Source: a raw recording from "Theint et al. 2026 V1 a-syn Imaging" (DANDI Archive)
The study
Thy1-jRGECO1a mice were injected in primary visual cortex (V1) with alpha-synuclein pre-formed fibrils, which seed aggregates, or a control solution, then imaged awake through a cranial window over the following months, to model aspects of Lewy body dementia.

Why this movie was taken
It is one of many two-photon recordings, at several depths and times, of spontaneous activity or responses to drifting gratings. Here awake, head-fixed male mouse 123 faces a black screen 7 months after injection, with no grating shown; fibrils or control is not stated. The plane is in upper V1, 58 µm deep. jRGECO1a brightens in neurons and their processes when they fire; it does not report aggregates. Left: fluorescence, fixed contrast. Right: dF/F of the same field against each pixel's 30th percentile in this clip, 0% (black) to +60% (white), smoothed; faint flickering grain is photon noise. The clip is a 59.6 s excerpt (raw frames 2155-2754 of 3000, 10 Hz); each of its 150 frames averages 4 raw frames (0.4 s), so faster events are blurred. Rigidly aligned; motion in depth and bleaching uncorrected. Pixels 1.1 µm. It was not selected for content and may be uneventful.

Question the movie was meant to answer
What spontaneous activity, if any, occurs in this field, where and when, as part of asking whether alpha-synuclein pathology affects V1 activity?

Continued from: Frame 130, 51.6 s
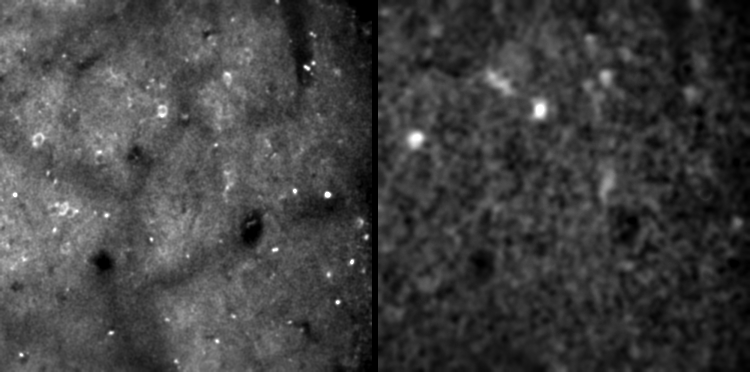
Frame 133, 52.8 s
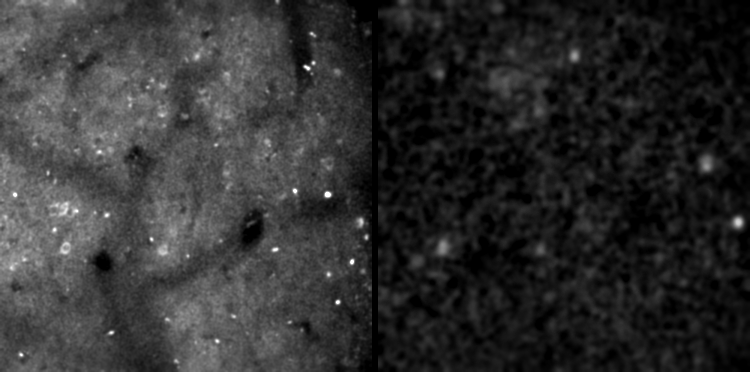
The 51.6 s pair of layer 2 cells falls silent, and a different cell takes over. The far-left and upper-field somata drop to about half by 52.0 s and to near baseline by 52.4 s, two steps of decline that calcium clearance after a burst explains well. The neuropil falls more slowly from its peak. The diagonal segment beside them barely dims at 52.0 s, shrinks by 52.4 s and leaves only a diffuse trace by 52.8 s. That slower decline favours a dendrite with continuing calcium entry.

A soma on the far right is faintly raised at 52.0 s, peaks at 52.4 s and dims to about half by 52.8 s, probably a short burst. The right-edge signal lies on a stable bright spot and flickers often, so it is poor evidence of firing. At 52.8 s the soma near the left-hand vessel brightens, the same cell that fired at 3.2, 7.2, 19.2 and 25.6 s, with a small soma high in the upper field. Their surroundings are only weakly raised, so separate spiking is likely.

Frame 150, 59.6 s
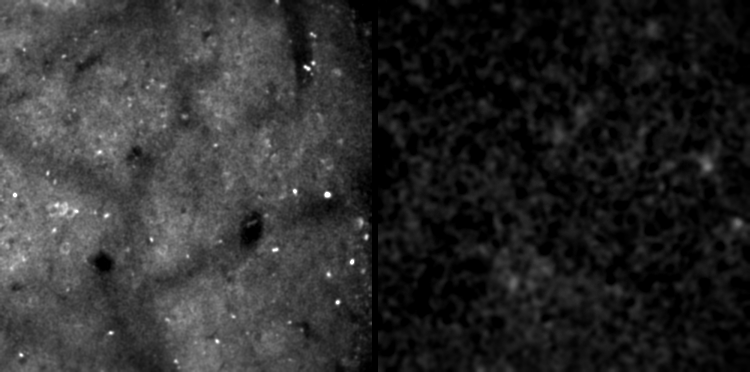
Three widely separated layer 2 cells fire in close succession here, the clearest small co-active group, before the network goes quiet. First, the soma near the left-hand vessel holds its signal to 53.2 s and fades by 54.0 s, as clearance would predict.

The triangular soma of 31.2 s, faintly raised at 55.2 s, peaks at 55.6 s with the same thin process lit. At 56.0 s the central upper soma, the cell that burst at 30.4 s, and an elongated cell to the right join it at full brightness while the neuropil stays near or below baseline, so field-wide drive is unlikely. The triangular cell then declines over about a second and the elongated one is at baseline by 57.2 s, but the central soma peaks again at 56.8 s and is still raised at 57.2 s, probably with a second burst. The triangular and central cells were also paired at 30.4–31.2 s, in the opposite order.

A long, thin process lights at the right edge at 56.8 s, probably a dendrite or axon. The far-right soma is weakly active at 57.6–58.4 s and a short process near the centre flashes at 58.8 s. No cell is convincingly firing at 59.6 s.

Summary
In the upper V1 of an awake mouse, pyramidal dendrites, local axons and probably the uppermost layer 2 cells share this plane. Spiking lets calcium in and jRGECO1a brightens, then dims within a fraction of a second; its half-decay in Thy1-jRGECO1a mice is 110–180 ms (PMC6181368). With no grating, somatic activity was sparse and mostly in single cells: the soma beside the left-of-centre bright spot (5.2 s), the one near the left-hand vessel (3.2, 7.2, 25.6 s), an upper-field soma (40.4 s) and the lower-left soma (37.2 and 45.2 s). Small groups lit up at 14.4–15.6, 16.8, 51.2–51.6 and 55.6–56.8 s. Dendrites were probably active at 1.2, 22.8 and 47.2 s. The neuropil rose and fell across the whole field within 0.4 s many times (4.4–4.8, 26.0–26.8 s), from roughly 9% below to 20% above baseline, more strongly in the first half minute than between 32 and 50 s. Fixed bright spots did not follow these swings and vessel outlines stayed put, so they probably report shared activity of axons and dendrites.

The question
Partly answered. Spontaneous activity very probably occurs, at two scales: brief, sparse bursts in scattered somata, most often in the upper field, near the left-hand vessel and at lower left, and field-wide neuropil pulses. The best single-cell evidence is at 25.2–26.4, 40.0–42.4, 44.0–46.4 and 55.2–57.2 s, where a cell's rise and fall differ from the neuropil's. Depth motion is not corrected, and small shifts cannot be excluded, but lateral shifts stay near 0.3 µm and fixed structure is no different across the large neuropil jumps, so nothing shows that depth motion adds and removes cells. The movie does not establish spike rates, or whether arousal or movement drives the pulses, because behaviour is not reported. It cannot show whether alpha-synuclein alters V1: treatment is unstated, there is no comparison here, and jRGECO1a does not report aggregates.

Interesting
First, some cells are active together more than once. The elongated upper-field cell and the soma below the large vessel, about 170 µm apart, light together at 12.0, 14.4–15.6 and 51.2 s, and the central upper and triangular somata pair at 30.4–31.2 and 55.6–56.8 s in opposite order. They could belong to recurring ensembles, or coincide by chance; confidence is low to moderate. Longer recordings compared with shuffled event times, with running and pupil size, would separate these.

Second, the focus and streak at 47.2 s brighten without a visible soma, as does the curved process at 1.2 s, although that process lit with the elongated cell at 22.8 s. These could be local dendritic calcium events in apical tufts, or spikes carried up from cells outside the plane; confidence is low to moderate. Simultaneous imaging of sparsely labelled tufts and their parent somata would test this.

Third, soma-like rings appear at only 58 µm, where layer 1 would be expected, since the border with layer 2 is typically near 120 µm (PMC7092962). Compression under the window, thinned layer 1 or an offset depth zero could explain this. I am fairly confident they are somata, but not of the cause. A depth stack from the pia and matched histology, compared with controls, would decide.

